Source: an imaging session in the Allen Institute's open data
# One picture in eight slowly lifts the inhibitory cells of a patch of visual cortex

Every so often, most of the inhibitory neurons in this patch of mouse visual cortex swell in activity together, stay high for ten seconds or so, and sink back. The swells look like waves of arousal. Yet roughly half of them come when one particular photograph, out of eight familiar ones, is being flashed. Two thirds of the cells are more active with that picture than with any other, although its individual flashes hardly move them.

The likely explanation starts from a second observation. Many of these cells are more active in front of a blank screen than in front of pictures. Seven of the photographs seem to hold them down, while the eighth lets them climb. Which inhibitory cells are active, and how strongly, depends on what has been on the screen over the last several seconds.

## The circuit and the experiment

Cortical inhibitory neurons fall into a few families. Parvalbumin cells inhibit the cell bodies of excitatory neurons, and somatostatin (SST) cells inhibit their dendrites. VIP cells mainly inhibit SST cells and are inhibited by them in return. Layer 1, just under the surface, holds further types such as neurogliaform cells. Earlier work shows that VIP and SST cells divide up the visual world: strong contrast drives SST cells and suppresses VIP cells, while weak contrast favours VIP cells (Millman and colleagues, eLife, 2020).

In this four-month-old female mouse, inhibitory neurons of all families carried the calcium indicator jGCaMP8s. Eight planes of primary visual cortex, each 400 µm wide and lying 44 to 310 µm deep, were imaged 9.5 times a second. They gave 465 cell bodies clear of the edges of the field. The families cannot be told apart in the recording, so every assignment of cell type below is a guess. Activity is given as percent fluorescence above baseline (ΔF/F), and differences as points on that scale.

The mouse had been trained to lick for water when a repeating picture changed. Pictures appeared for 250 ms every 750 ms, with grey between, and the local signal rose within about 50 ms of each onset. A typical run of one picture lasted 13 flashes. The hour contained 299 changes and 200 omitted flashes, with five minutes of grey screen on either side and a film at the very end. Pictures are called here by their catalogue numbers.

The mouse reported 77% of changes in the first 26 minutes and only 11% afterwards. It licked at 3 of 45 sham changes. It ran for 81% of the hour, so this is mostly the cortex of a running animal.

## Six cells in ten climb when a flash is left out

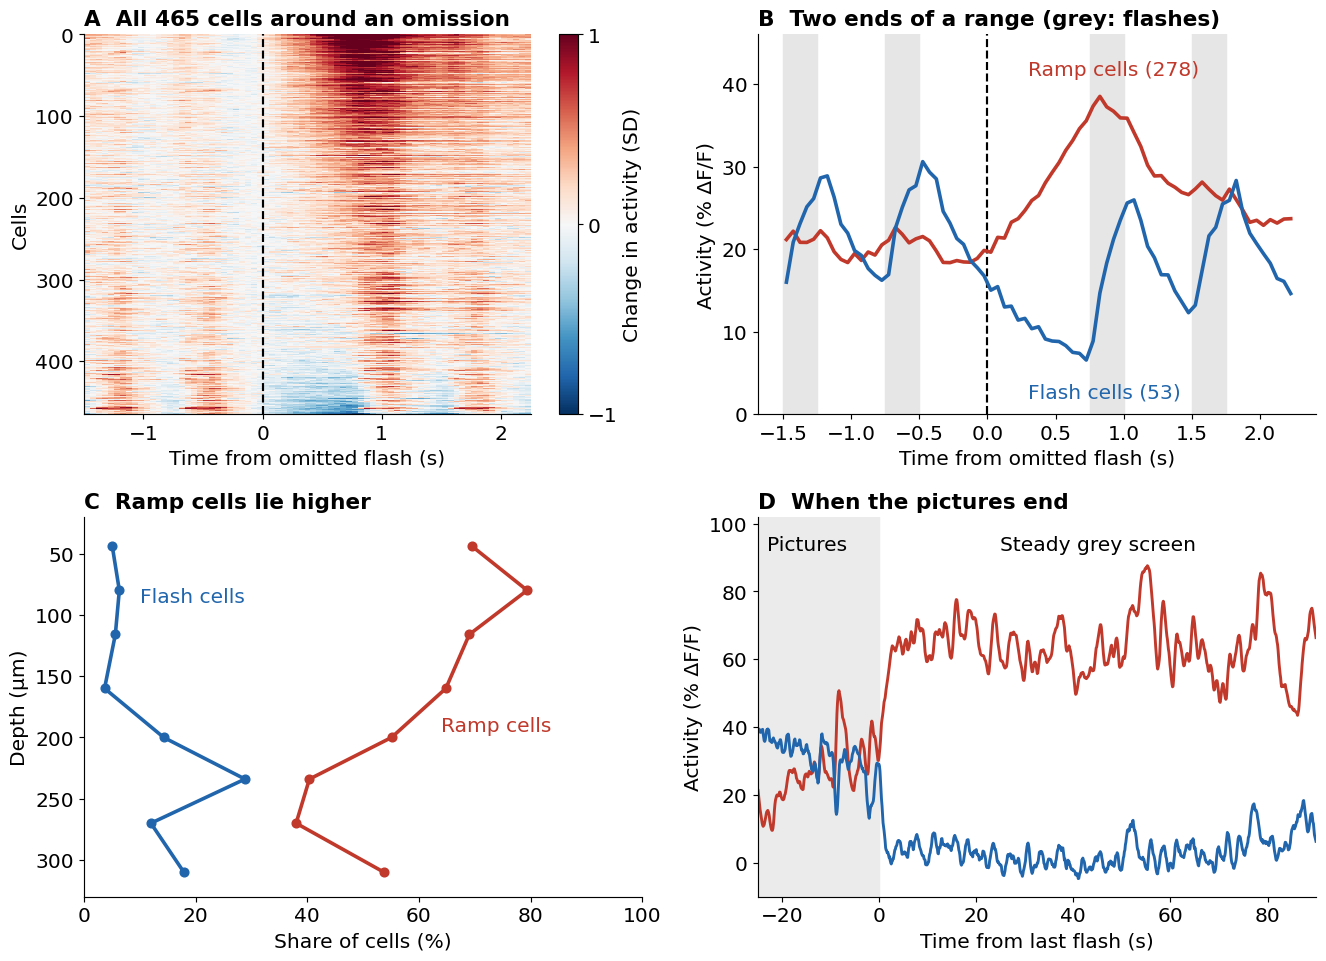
When a flash was omitted, 278 cells (60%) rose steadily until the next picture arrived, by 14 points on average. I call these ramp cells. Another 53 (11%) did the opposite. These flash cells jumped by about 8 points at each picture and sank by 11 points when it failed to come. The remaining 134 cells showed no reliable change during the omission. The groups are parts of a continuous range, but a cell's place in that range was stable. Of 221 cells that ramped in one half of the omissions, 219 also rose in the other half.

Depth mattered. From 44 to 160 µm, 71% of cells ramped and 5% were flash cells. From 200 to 310 µm, the shares were 47% and 18%. The gradient held among both clean and noisy cells.

Omission ramps are a known trait of VIP cells viewing familiar pictures (Garrett and colleagues, eLife, 2020), and the flash cells behave as SST or parvalbumin cells might. What stands out here is how widespread ramping is. VIP cells are a minority of inhibitory neurons, yet ramp cells made up 69% even of the shallowest plane, nominally in layer 1. The surrounding fibres also ramp, but half of all cells still did so after a harsher removal of this background light. Unless the sample strongly favoured VIP cells, other families probably ramp too.

## The ramp looks like release from suppression

A ramp could announce that an expected picture is missing. It could also be a cell recovering from the last picture. The rise began about half a second after the previous picture ended, just as the next was due, so its timing fits either account. The long grey periods are more telling.

When the task ended, ramp cells climbed for about three seconds and then stayed high for the whole five minutes. Their mean activity went from 28% in the last three minutes of pictures to 63% in the first three of grey, and 93% of them rose. Flash cells fell from about 31% to 5%. The mirror image occurred when the task began: ramp cells dropped from 27% to 12%, while flash cells rose from 5% to 34%. The baseline drifts over the hour, and against a fixed one ramp cells were more alike in the two grey periods, at 42% and 57%. But a slow drift cannot produce steps in both directions. The mouse ran only about 5 cm/s faster in the grey periods.

Not every ramp cell followed this pattern. Still, 156 of them were more active in both grey periods than during the seven ordinary pictures, and only 22 were less active in both. This suppression is easy to overlook, because it is sustained. Measured against the moment just before a flash, most ramp cells show a small positive blip, much of which may be stray light from neighbouring fibres.

The simplest reading is that each flash renews a suppression that takes seconds to wear off, and an omission reveals the start of the recovery. Spike recordings in this task led to a similar view: firing in visual cortex ramps straight through the time of the missing picture (Nitzan and Buzsáki, Science Advances, 2025). The drive that lifts the cells appears to depend on the animal's state, since ramps reached 16 points during running and 8 points in the 24 omissions when the mouse stood still.

## One picture lets the population build up

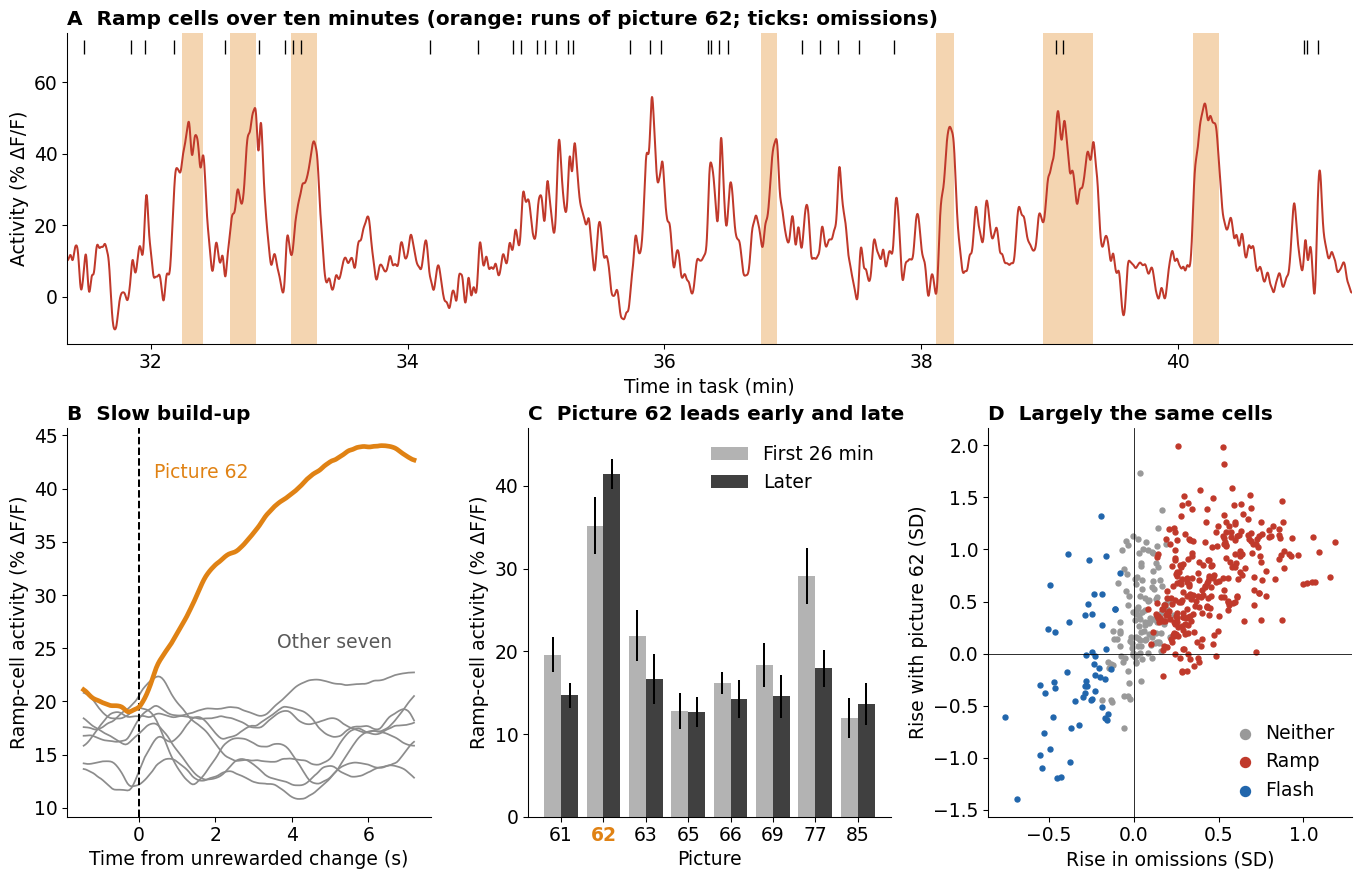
Ramp cells averaged 39% with picture 62 and 17% with the others, from the fifth to the twelfth flash of a run. All 38 runs of that picture lifted them above the median for other runs. Sliding the picture sequence against the activity gave differences of at most about 8 points, against the 23 observed. Picture 62 was the favourite of 315 cells (68%), and no other of more than 31. Cells that fluctuate together can share a favourite by chance, so the size of the lift is the stronger evidence.

The effect was slow. After unrewarded changes it reached half its size in about 1.7 seconds (95% range 0.9 to 3.0) and levelled off after about six seconds, or eight flashes. A stop for water delayed it. When another picture took over, half of it was gone within two seconds. The indicator alone is unlikely to set this pace, because the same cells shed half of an omission ramp in about half a second. Activity stayed high through the grey gaps. The response locked to each flash was among the smallest for any picture, 1.8 points against 5.1 for the strongest.

Running does not explain the build-up, although arousal and eye movements could not be checked. The mouse ran at 33 cm/s during picture 62 and 32 cm/s during the others. When it stood still, ramp cells showed the same contrast, 30% against 6%. The recent presence of this one picture predicted 17% of the variance in their pooled activity on held-out stretches, twice as much as running did. The preference appeared at every depth, in 49% to 78% of cells, and equally in all four quarters of the field. After the harsher removal of background light, 281 cells still showed it.

The cells that rose most during omissions of the other pictures also rose most with picture 62 (rank correlation 0.58). In the other direction, 26 of the 53 flash cells were significantly lowered by it. To this network, picture 62 is partway to a blank screen. My guess is that it has little contrast in the region of space that this patch of cortex sees. It would then recruit SST cells weakly and allow VIP-like cells to gain ground with each cycle. The photographs were not available, so this is untested. Nor does a slow rise require weak contrast: VIP and parvalbumin cells both build up over seconds during a sustained high-contrast stimulus (Heintz and colleagues, Nature Communications, 2022).

Two results argue against a simple seesaw between the two groups. Picture 61 left the flash cells as quiet as picture 62 did, yet produced no comparable build-up. And among the 134 cells with no omission response, 81 also favoured picture 62. Some opposition remains possible. Once pictures and running were accounted for, the correlation between the groups was near zero, but it became −0.2 with the harsher removal of background light. The suppression may also come from cells that were not imaged, or picture 62 may supply a slow excitation of its own.

## The cells signal changes that the mouse misses

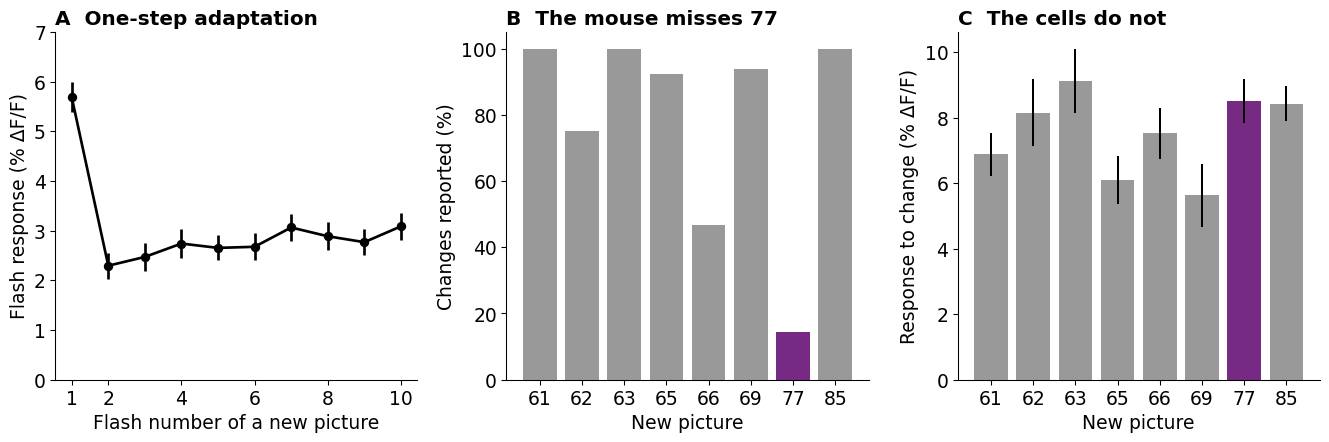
Alongside this slow build-up runs a fast form of adaptation. The first flash of a new picture evoked 6.4 points across the population, against 3.0 for later repeats. It was significantly stronger in 261 cells and weaker in only 2. Adaptation was complete in one step. In unrewarded runs, where drinking does not interfere, the response fell from 5.7 points to 2.3 at the second flash and stayed between 2.5 and 3.1 thereafter. Depression of picture-specific excitatory inputs would explain this. A single omission did little to boost the next response of flash cells: they rose from a lower level and peaked at 26%, against the usual 30%.

The mouse had a peculiar weakness. While it was working, it reported only 2 of 14 changes to picture 77 and 7 of 15 to picture 66, but nearly all changes to the other six. It did report 12 of 14 changes away from picture 77. The inhibitory cells had no such weakness. Their response to its arrival was 8.5 points, within a range of 5.6 to 9.1 across pictures. Repeats of picture 77 also drove them well, so the extra response to the change was an ordinary 4 points.

A readout of the first 300 ms of population activity, tested on held-out trials and set to 10% false alarms over all pictures, caught 11 of those 14 changes. It caught 85% of all rewarded changes and about two thirds of those missed during the working period. Responses were slightly larger on rewarded trials, by 1.7 ± 0.7 points after allowing for picture and speed, though these trials also came earlier in the hour. Even so, most misses happened with the change detectable in primary visual cortex. The failure may lie in how later circuits turn that signal into a lick.

## Nine cells in ten fall when the mouse stops to drink

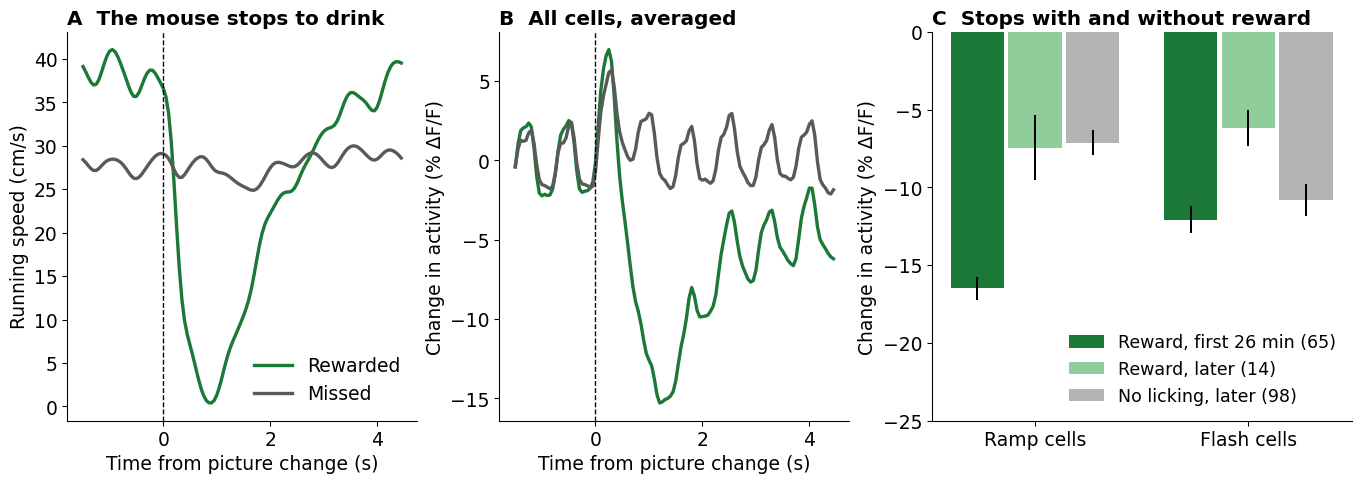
VIP cells across the cortex are excited by reward during the initial learning of an auditory task (Szadai and colleagues, eLife, 2022). This trained mouse showed almost nothing of the kind. Between 0.75 and 1.5 seconds after a rewarded change, 418 cells (90%) were significantly below their earlier level and only 4 were above it. Mean activity went from 20% to 7%. With the harsher removal of background light, 319 cells still fell. About two seconds after the water arrived, only 26 cells were elevated. Missed changes produced no fall. Changes to and from picture 62 are left out of these figures.

Much of the fall comes from stopping. The mouse braked from 37 to 3 cm/s to drink, and about 100 similar stops without licking lowered the population by 8 points, compared with 13 for rewarded stops. Flash cells lost about 11 points either way. Ramp cells lost 7 points without reward and 15 with it, but that gap need not be due to the water. Nearly all stops without licking came after the mouse had given up, when ramp cells had less activity to lose. The 14 rewarded stops of that period lowered them by only 7 ± 2 points.

Over the whole task, 351 cells were positively correlated with running speed and 9 negatively. The coupling was weakest in the shallowest plane (median correlation 0.06) and strongest in the two deepest (0.32 and 0.27). For flash cells it depended on having something to look at. In 24 stops in front of the grey screen, where they were already quiet, they did not fall at all (a rise of 4 ± 2 points). That argues against mere movement of the brain, and it resembles SST cells, whose response to running depends on visual stimulation (Pakan and colleagues, eLife, 2016). Running probably supplies a shared drive that is withdrawn at each halt. Any reward excitation here is too small to overcome that loss.

## The mouse gives up, and the circuit largely carries on

The collapse in performance after 26 minutes left the omission ramp untouched, at 14.3 points before and 14.4 after. The ramp therefore does not depend on the mouse working for water. Flash cells adapted modestly over some 4,600 flashes. Their response fell by roughly 10% to 20% between the first and last ten minutes, depending on how baseline and background are drawn.

The population's response to a change shrank from 7.5 to 5.8 points. Its response to repeats also shrank by about a quarter, so changes stood out in the same proportion. The late misses still carried a readable change signal in 59% of cases.

Picture 62 came to stand alone. Its advantage in ramp cells widened from 16 to 27 points, and the number of cells favouring it rose from 191 to 336. Of the original 191, 183 kept their preference. While the mouse was working there was a close second: picture 77 held ramp cells at 29%, against 35% for picture 62, and was the favourite of about 115 cells. Later it gave only 18%. Because the mouse usually missed it, its early runs escaped the fall that comes with drinking, which may be part of the reason. Disengagement and elapsed time cannot be separated in one session.

## Dense activity still identifies the picture

These cells were seldom silent. The typical cell stood clearly above its own floor for 45% of the task. Its activity was only mildly skewed towards high values (skewness 0.6), and fewer than 2% of cells showed rare, isolated peaks on a quiet background (skewness above 3). Large events, exceeding five times the noise, came about 1.3 times a minute in the median cell. They rose by about 86 points and lasted 2.4 seconds at half height. Such events are probably episodes of raised firing rather than single spikes.

Tuning was broad. On a sparseness scale where 0 means equal activity for all pictures and 1 means activity for only one, the median cell scored 0.07 for all activity above its floor. Responses locked to the flash were more selective, at 0.28. In all, 444 cells differed reliably between pictures. Together they identified which of the eight was on the screen in 99% of held-out flashes, and the 53 flash cells alone managed 97%. Accuracy was still 98% at the end of the grey gap, although lingering calcium contributes to that.

This is what one would expect if each interneuron pools many excitatory neighbours with a slight bias. Their activity is broad, but it has a distinct pattern for each picture, and for at least one picture a very different overall level. If many of the lifted cells are VIP cells, excitatory neurons could then receive less inhibition rather than more. Whether that level belongs to picture 62 itself, or only to the part of it seen by this patch of cortex in this mouse, one session cannot say.

